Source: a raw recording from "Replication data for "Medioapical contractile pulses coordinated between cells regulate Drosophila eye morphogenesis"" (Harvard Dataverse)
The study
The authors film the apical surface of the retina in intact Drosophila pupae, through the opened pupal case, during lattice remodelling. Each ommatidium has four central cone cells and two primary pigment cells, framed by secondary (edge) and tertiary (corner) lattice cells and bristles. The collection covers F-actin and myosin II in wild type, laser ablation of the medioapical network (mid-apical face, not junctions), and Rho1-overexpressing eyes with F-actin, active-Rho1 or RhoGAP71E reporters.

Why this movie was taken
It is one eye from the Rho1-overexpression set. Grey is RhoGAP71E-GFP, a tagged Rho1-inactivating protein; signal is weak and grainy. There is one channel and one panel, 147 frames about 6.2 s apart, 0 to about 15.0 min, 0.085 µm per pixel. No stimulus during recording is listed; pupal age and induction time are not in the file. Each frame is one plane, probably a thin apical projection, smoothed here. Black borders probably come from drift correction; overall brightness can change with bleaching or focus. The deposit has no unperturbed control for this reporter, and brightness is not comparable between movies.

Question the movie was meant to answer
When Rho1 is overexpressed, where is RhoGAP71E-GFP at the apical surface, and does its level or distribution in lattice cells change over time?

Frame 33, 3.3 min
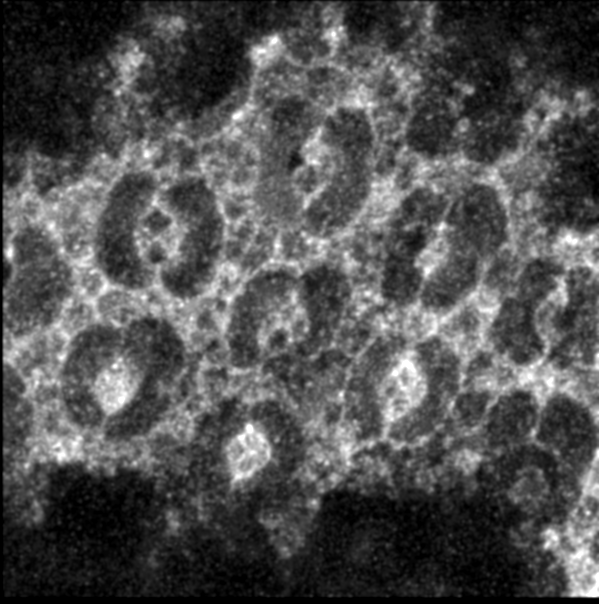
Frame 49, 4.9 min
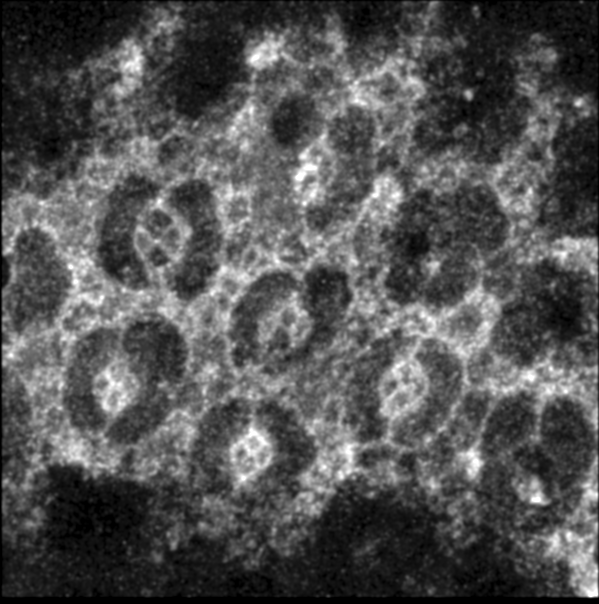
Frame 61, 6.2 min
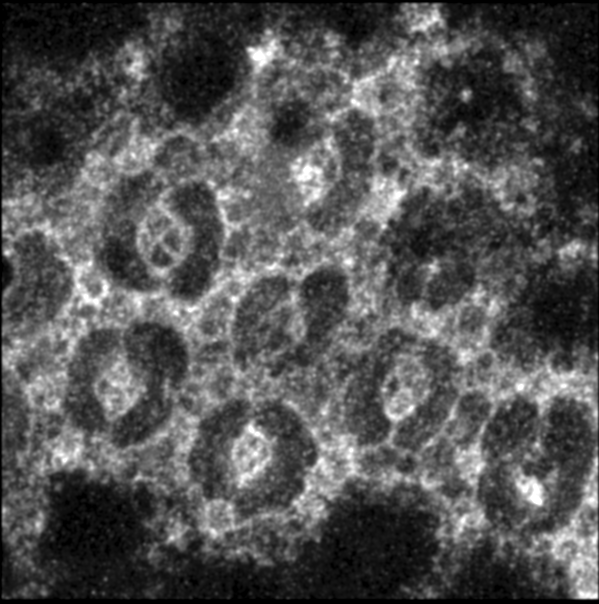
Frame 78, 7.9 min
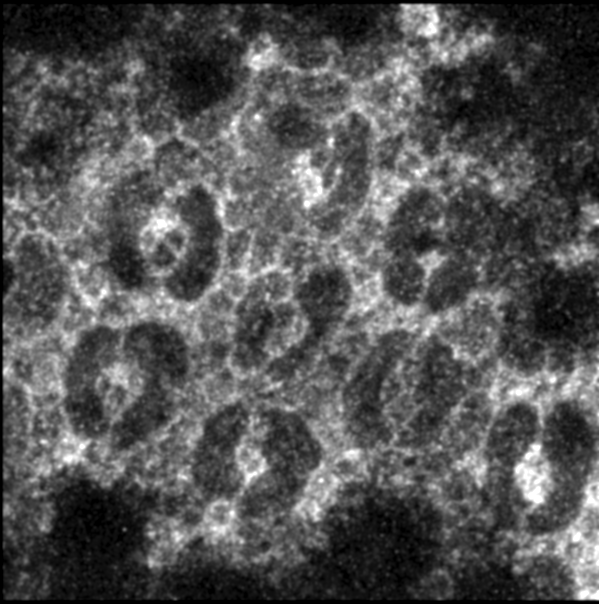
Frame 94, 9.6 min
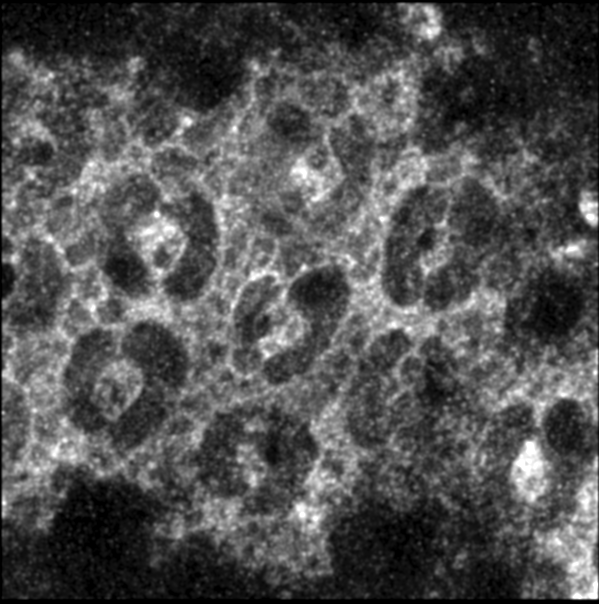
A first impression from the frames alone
The four cone cells of one cluster empty of RhoGAP71E and then refill one at a time, in order round the cluster. Seen: the right-hand and upper faces dim first, and by about 4.9 min four dim faces stand between GAP-lined borders. The upper face refills from about 6.5 min, the right-hand face after about 9 min and the lower face by about 12 min. The upper and left-hand faces begin to dim again near 14 min. Each face changes over one to three minutes while borders only about a micrometre away stay bright. Inference: sister cone cells may run separate slow cycles of medioapical GAP recruitment, perhaps following Rho1 activity, or their apices may rise and sink one by one. A uniform focus shift does not explain the order. One cycle cannot establish a rhythm or true rotation.

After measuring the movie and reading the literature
Neighbouring cone cells brighten at different times
In two fly eyes making extra Rho1, neighbouring cone cells, the central lens-forming cells of each eye unit, gained and lost signal from a Rho1-inactivating protein at their tops at different times over minutes, although a single image plane cannot show whether the protein or the cell surface moved.

The deciding tests come first because they cannot be run. Whether protein is recruited or the cell top moves through focus needs a membrane marker or full-depth stacks, and this deposit has one channel and one plane. Projection of a thin layer could therefore have produced the brightening. My averaging (three frames, or light smoothing) could not have produced a stagger of minutes. Choice of excerpt is a limit: clusters were picked for visibility.

What is seen: in 12 of 12 measured cone-cell faces, in four clusters of two Rho1-overexpressing eyes, RhoGAP71E-GFP signal rises or falls far beyond noise. In the named cluster the upper, left, right and lower faces reach half-rise at 6.7, 8.6, 10.1 and 11.5 min, an order kept in 30 of 30 jitters. All 12 sister pairs have frames in opposite states, 11-51% of the time. Yet 8 of 12 are positively correlated at 0.18 or above, so they are staggered, not independent and not in antiphase. Most faces show less than one full cycle, so no rhythm is claimed.

The first reader overstated three points. Only one face of four clearly empties within the movie, with one partial. The order is not circular. The borders are not steady, but follow their brighter neighbour.

Against my own first reading: dim faces looked wide and bright ones narrow, with strong correlations. A null test that only brightened faces on fixed geometry reproduced most of that shrinkage for two of three faces tested, and Eye 1 areas correlate weakly in five of eight faces. The upper face alone exceeds the bias. Sisters trading area is withdrawn.

Whole-field focus drift is unlikely alone: clusters move in opposite directions at the same time, and lattice signal around this cluster is flat. Total in-plane signal over the cluster falls and doubles again (74, 44, 94), which fixed label merely crowding would not give, but vertical motion would. Recruitment and loss of GAP at each apex is favoured at about 0.55, vertical motion of single apices about 0.33. A link to active Rho1 or to contraction is untested, as is any dependence on excess Rho1.

The source paper could not be opened; its record names medioapical pulses and lattice cells. The nearest paper opened, PMC10659369, ties the same GAP to ending RhoA pulses in embryos. What is left as new is its staggered behaviour in sister cone cells, a new example of a known kind.

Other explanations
1. Single apices rise into and sink out of a thin imaged layer (about 0.33). FOR: one plane deposited; borders and faces brighten together; the LL cluster follows local lattice level (rho 0.96); R and bottom clusters lie near fading field edges. AGAINST: borders remain resolved when faces are dim; lattice around UL is flat (124-139) with stable sharpness. Not excluded.
2. Whole-field focus or tilt as sole cause (about 0.05). AGAINST: UL and mid clusters rise while LL, bottom and midR fall; Eye 1 has no common order. FOR: UL order is roughly top to bottom.
3. Apical narrowing crowding a fixed amount of label (about 0.07). AGAINST: outline 18.5-23.4 um2 (threshold 110, with a short dip near 8 min) while mean signal rises 1.8-fold. FOR: area is lower in bright frames, partly a segmentation effect.
4. Circular order or relay between cells (below 0.05). AGAINST: order not circular in 1 of 1 cluster timed, and different in Eye 1.

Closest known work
Nearest opened: PMC10659369 (passages). RhoGAP71E (C-GAP) ends RhoA signalling in fly mesoderm pulses, and co-raising RhoGEF2 and C-GAP gives waves. Same GAP; different tissue and much faster (RhoA to myosin 3.6 s). Left as new: separate minute-scale RhoGAP71E changes in sister cone cells of the pupal eye.
PMC9206115 (opened in passages): RGA-3/4 follows Rho by 15-18 s in starfish and frog. Same idea of a GAP following Rho; other protein and time scale.
PMC5443664 (opened in passages): myosin II sets cone-cell apical area; live imaging every 10 min. Same cells; no GAP or pulses in the passages read.
PMC7403717 (opened, no match for the GAP): apical pulses in mesoderm, from its abstract.
PMC10737437 (source, not openable): medioapical pulses in the same retina, by record only.

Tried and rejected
Withdrawn from the first version: 'sisters trade area within a fixed outline'. Of six area pairs in UL only three are negative and weakly (-0.15, -0.20, -0.15 or less), one is +0.70, and summed area runs from 6.1 to 15.7 um2, itself biased (the coefficients are in its matrix). Withdrawn: 'bright means narrow' as a general result, after the null test and weak Eye 1 areas. Rejected: circular order; fixed order; whole-field focus as sole cause; splices or repeats; borders as a steady reference. Cluster outline at threshold 125 broke up and was not used. Seeds were set by hand from montages in both movies, and the Eye 1 clusters and faces were chosen for visibility, not at random. The mid cluster was followed only to frame 74.

